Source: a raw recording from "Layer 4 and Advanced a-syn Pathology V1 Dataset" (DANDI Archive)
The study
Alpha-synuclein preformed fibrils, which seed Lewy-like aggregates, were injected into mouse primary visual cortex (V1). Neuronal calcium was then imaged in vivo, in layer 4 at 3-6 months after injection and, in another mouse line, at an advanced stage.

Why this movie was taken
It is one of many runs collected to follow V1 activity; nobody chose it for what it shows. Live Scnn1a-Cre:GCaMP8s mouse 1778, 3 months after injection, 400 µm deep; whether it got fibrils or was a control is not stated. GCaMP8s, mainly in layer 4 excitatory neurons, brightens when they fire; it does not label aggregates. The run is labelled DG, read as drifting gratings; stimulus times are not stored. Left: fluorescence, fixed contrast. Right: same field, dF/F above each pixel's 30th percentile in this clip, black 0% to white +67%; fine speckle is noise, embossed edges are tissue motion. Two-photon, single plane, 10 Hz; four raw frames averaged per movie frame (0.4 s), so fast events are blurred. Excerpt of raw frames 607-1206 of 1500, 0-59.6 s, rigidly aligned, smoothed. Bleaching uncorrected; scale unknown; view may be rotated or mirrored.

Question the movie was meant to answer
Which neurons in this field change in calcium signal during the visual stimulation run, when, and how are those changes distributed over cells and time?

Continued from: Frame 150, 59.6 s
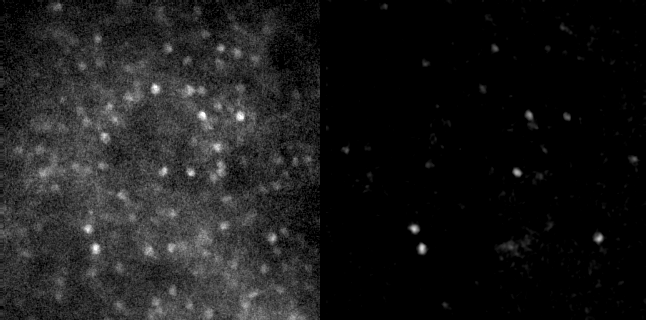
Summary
Layer 4 excitatory neurons receive thalamic and recurrent cortical input. When they spike, calcium enters and GCaMP8s brightens; clearance then dims it. Through the minute, activity stayed sparse and passed among small, changing sets of cells. About eight somata were above baseline at 0 s. Upper-arc cells rose together near 7.6 s and mostly dropped out by 10 s. A compact set fired at 11.2 s while neuropil fell, and broader groups followed at 14–15 s and 25.2 s. One flank cell and the far marginal cell stayed strong from 28.4 to 34.0 s, probably through repeated spiking. A flank soma brightened with a local halo near 42 s, and two marginal neurons were strong from about 50 to 57 s before fading.

Neuropil repeatedly lost 10–20% of its fluorescence and recovered, with lows mostly about 4 s apart. The somata kept their pattern through most of these falls, so changing shared drive is likelier than depth shifts. Movement did displace the tissue near 5 and 57–59.6 s, with a smaller focal change near 35.6 s, and slow drift changed which cells were in focus over tens of seconds. No lasting change in overall activity was evident. Treatment and aggregates are unknown, so nothing here bears on pathology.

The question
Partly answered. The movie shows which cells changed and when. An upper-arc soma, the brightest cell and its neighbour were high at 11.2 s. The touching arc pair, both flanks, the lower cell of the stacked pair and the far marginal cell were high at 25.2 s. A flank soma with its halo was prominent at 43.2 s. Two neighbours first strong at 36.4 s, with one marginal cell, were highest at 59.6 s. Responders were scattered, with recurring cells in the arc, its flanks and the margins. Most responses lasted one to a few seconds, some longer. The 4 s neuropil rhythm may mark the stimulus cycle, but somatic onsets showed no clear preference for a phase of it, and without stimulus times none can be tied to gratings. Slow drift, averaging and the clip-based baseline make weak rises, long elevations and apparent silencing uncertain.

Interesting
1. Neuropil across the whole field rose and fell together about every 4.0 s, and a peak near 4 s also appears in another run from this mouse and in runs from two other mice, though not in two further runs. A repeating stimulus is a likely cause: in layer 2/3 of mouse V1, neuropil responds to gratings more reliably than neighbouring somata (PMC5519560). Moderate confidence in the rhythm, lower in its cause, since light collection could also vary. Stimulus timestamps and a run with a blank screen would test this.

2. Touching neighbours sometimes rose together and then diverged: the arc pair at 25.2 s, the stacked pair from 28.4 to 32 s. They may share input but differ in tuning or inhibition. Moderate confidence in the divergence, low in its cause; signal spillover could exaggerate the shared rises. Source separation, repeated gratings and paired recordings would help.

3. Diffuse signal was sometimes confined, around the flank soma near 43 s and below centre at 59.2–59.6 s. The flank patch was also brighter near 13–19 s, when the same cells were in focus, so structures just out of plane probably contribute alongside local dendritic or axonal activity. Moderate confidence that it is local, low in its source. Z-stacks and separate axon- and soma-targeted indicators could distinguish these.

